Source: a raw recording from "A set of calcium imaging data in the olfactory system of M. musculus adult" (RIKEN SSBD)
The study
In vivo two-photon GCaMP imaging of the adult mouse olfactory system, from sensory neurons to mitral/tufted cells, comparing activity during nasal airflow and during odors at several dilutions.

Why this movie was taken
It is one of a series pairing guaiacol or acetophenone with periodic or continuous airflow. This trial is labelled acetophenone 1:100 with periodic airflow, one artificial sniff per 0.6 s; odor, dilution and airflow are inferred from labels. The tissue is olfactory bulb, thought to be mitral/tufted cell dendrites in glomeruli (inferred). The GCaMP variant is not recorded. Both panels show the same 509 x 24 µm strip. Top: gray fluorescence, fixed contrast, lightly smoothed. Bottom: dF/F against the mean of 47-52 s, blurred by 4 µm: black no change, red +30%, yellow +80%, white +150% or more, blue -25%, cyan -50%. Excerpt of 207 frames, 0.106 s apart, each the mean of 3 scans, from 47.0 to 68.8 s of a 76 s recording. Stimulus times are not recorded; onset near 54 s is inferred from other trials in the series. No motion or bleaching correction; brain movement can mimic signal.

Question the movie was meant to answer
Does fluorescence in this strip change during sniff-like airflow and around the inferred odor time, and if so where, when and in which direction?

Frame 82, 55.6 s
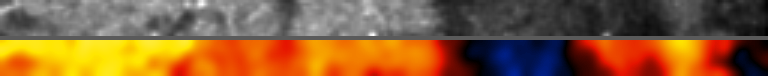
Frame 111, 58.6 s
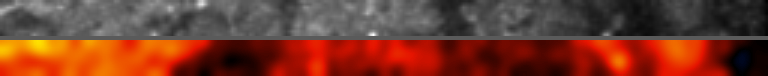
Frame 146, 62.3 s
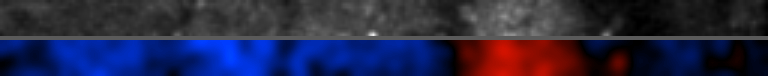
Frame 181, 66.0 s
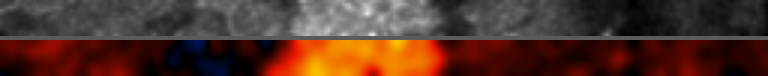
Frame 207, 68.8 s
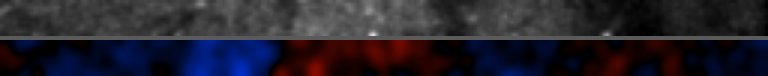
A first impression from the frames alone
One glomerulus's sniff-locked calcium cycle returns about four times larger after the odor and stays enlarged for 8 s. Seen: before odor this region swings about 10-18% around its mean. After a brief silence its peaks jump to about 44% at 62.6 s and 58% at 63.2 s, hold near 60-67%, and are still about 60% at 68.5 s. Troughs return near the mean, so the sniff-locked component grew rather than the baseline. The border is sharp, and the far stretch, which responded as strongly to odor, rebounds far less. Per the notes, it recurs in a second acetophenone trial and after guaiacol, and no cycling follows odor under continuous airflow. Inference: glomerulus-specific gain of airflow response, disinhibition, or trace odor sensed by a very sensitive receptor. The background does not predict an after-effect of this size.

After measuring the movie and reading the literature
Bigger sniff response in one glomerulus after odor
In 3 of 3 trials with artificial sniffing, one small module of a mouse's olfactory bulb fell quiet for about a second and a half after an odor stopped, then answered each sniff with a calcium swing about 2.3 times larger than before and held that level for at least five seconds; leftover odor has not been ruled out and is the likelier cause.

What cannot be settled comes first. Nothing recorded the odor at the nose, no blank pulse was given, and the first 47 s and last 7 s are missing, so the cause is untested. The claim concerns one glomerulus in 3 of 3 trials with pulsed airflow.

Each glomerulus gathers sensory axons carrying one receptor type, and many sensory neurons also respond to air movement, so a sniff rhythm before odor is expected. In glomerulus G this rhythm is larger after odor: 0.47 to 1.07 peak-to-trough here, 0.49 to 1.09 in a second acetophenone trial and 0.42 to 1.02 after guaiacol. The gain is 2.2-2.4-fold; the reader's fourfold compares peaks with the mean. The average rose too, since troughs that used to dip below the mean now only reach it. All 18 sub-areas examined grow.

After offset every odor-excited area undershoots while airflow seems to continue, because the odor-suppressed neighbour keeps cycling. G then returns over about five sniffs and stays nearly flat, in step with offset even when odor came half a second later. The left neighbour, with an equal airflow response before odor, does not grow, and the suppressed glomerulus weakens. Far left and right areas grow 1.7-1.8-fold after acetophenone, less or not at all after guaiacol.

A pure gain increase should leave timing unchanged. If the sniff clock ran on, the added part of the cycle leads by 36-50 degrees, between airflow (0) and odor (72-86), in 3 of 3 trials. This favours something odorous, either a trace left behind or a scented post-odor air stream, sensed by a sensitive receptor; incomplete clearance is a published caution. Against it stand the near-flat plateau, the equal size after two odors, an odor-driven neighbour that does not grow, an unshifted right spot, and little tonic signal under continuous flow, though adaptation could hide one. I put a chemical cause at about 55% and a gain change at about 30%.

Continuous-flow trials have no airflow cycle, so they cannot test gain, and one of the three moved. Fine patterns in G and its neighbour change somewhat after odor, so a slight focus change or different active dendrites remain possible. Averaging and colour scaling cannot create the ratio, though indicator nonlinearity could inflate it.

The nearest paper opened, PMC13066794, reports after-effects lasting seconds but inverted relative to the odor. What is left as new is a sustained, sniff-locked enhancement in an odor-excited glomerulus. The source paper could not be read and may plot it.

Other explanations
1. Glomerulus-specific gain increase of the airflow response, at sensory neurons or in the bulb, about 30%. For: almost no decay, equal size after two odors, B unchanged, back to 0.47 in the next-numbered trial (115 then 116). Against: timing shift in 3 of 3 trials, raised mean, and L and R also growing after acetophenone. A gain that also speeds the response is not excluded.
2. Return of an unadapted airflow response after a pre-odor state adapted by long sniffing, about 8%. For: the first 47 s are not in the excerpt. Against: flat in 47-54 s, nearly flat for 5 s after.
3. Globally stronger airflow, about 3%. Against: B unchanged, I falls.
4. Post-inhibitory rebound alone, about 2%. It may explain the delayed return, not a plateau in one of several undershooting areas.
5. Motion, focus or processing artefact, about 2%. A slight focus change is possible, but it would have to be offset-locked, repeat in 3 of 3 trials and enlarge 18 of 18 parts of G while sparing B.

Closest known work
Nearest opened: PMC13066794 (passages). Mouse mitral/tufted glomeruli show odor-specific activity lasting seconds after odor. Same: after-effects following offset in mitral/tufted dendrites. Different: their after-patterns are anticorrelated with the odor response; here an odor-excited glomerulus is enhanced. What is left as new: the effect is a larger sniff-locked cycle under labelled controlled airflow, in one glomerulus, growing over about five sniffs to a plateau.
PMC6597857 (passages): artificial inhalation with two-photon imaging; small post-odor transients attributed to incomplete odor clearance. Same: post-odor response to sniffed air. Different: immediate and small, not a growing plateau.
PMC4585128 (passages): prolonged odor reduces later odor responses for minutes; opposite sign, tests odor rather than airflow.
PMC13116878 (passages): airflow drives glomeruli unequally; no post-odor gain in the passages read.
PMC3610170 (passages): offset responses explained by changed sniffing; excluded here only if airflow is fixed as labelled.
PMC3027679 (abstract only): nasal flow rate shapes bulbar odor responses; not an after-effect.
Patterson et al. 2013 PNAS, odor afterimage: cited in PMC13066794, not opened.

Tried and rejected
Sideways motion: at most 1 displayed px in periodic trials. Repeated frames or saturation: none that matter after odor. Airflow stopping during the silence: rejected, because the suppressed glomerulus keeps cycling. Stronger airflow for all: rejected by unchanged B and reduced I. Pure multiplication of the airflow cycle: disfavoured by timing in 3 of 3 trials. My earlier statement that absolute phase was undecidable is withdrawn: pooling all areas, windows and trials fixes the frequency well enough, provided the clock ran on. Trial 113 as a clean control: rejected for motion. Decay as a sign of washout: at most 2% per s, p=0.09, 0.96 and 0.03. Processing: each frame is a mean of 3 scans (0.106 s), about six per sniff, which blunts all cycles alike; dF/F scaling and gamma do not enter the amplitude ratios. Indicator nonlinearity could exaggerate the ratio because the mean is raised; it was not testable. The excerpt hides 0-47 s and 69-76 s.

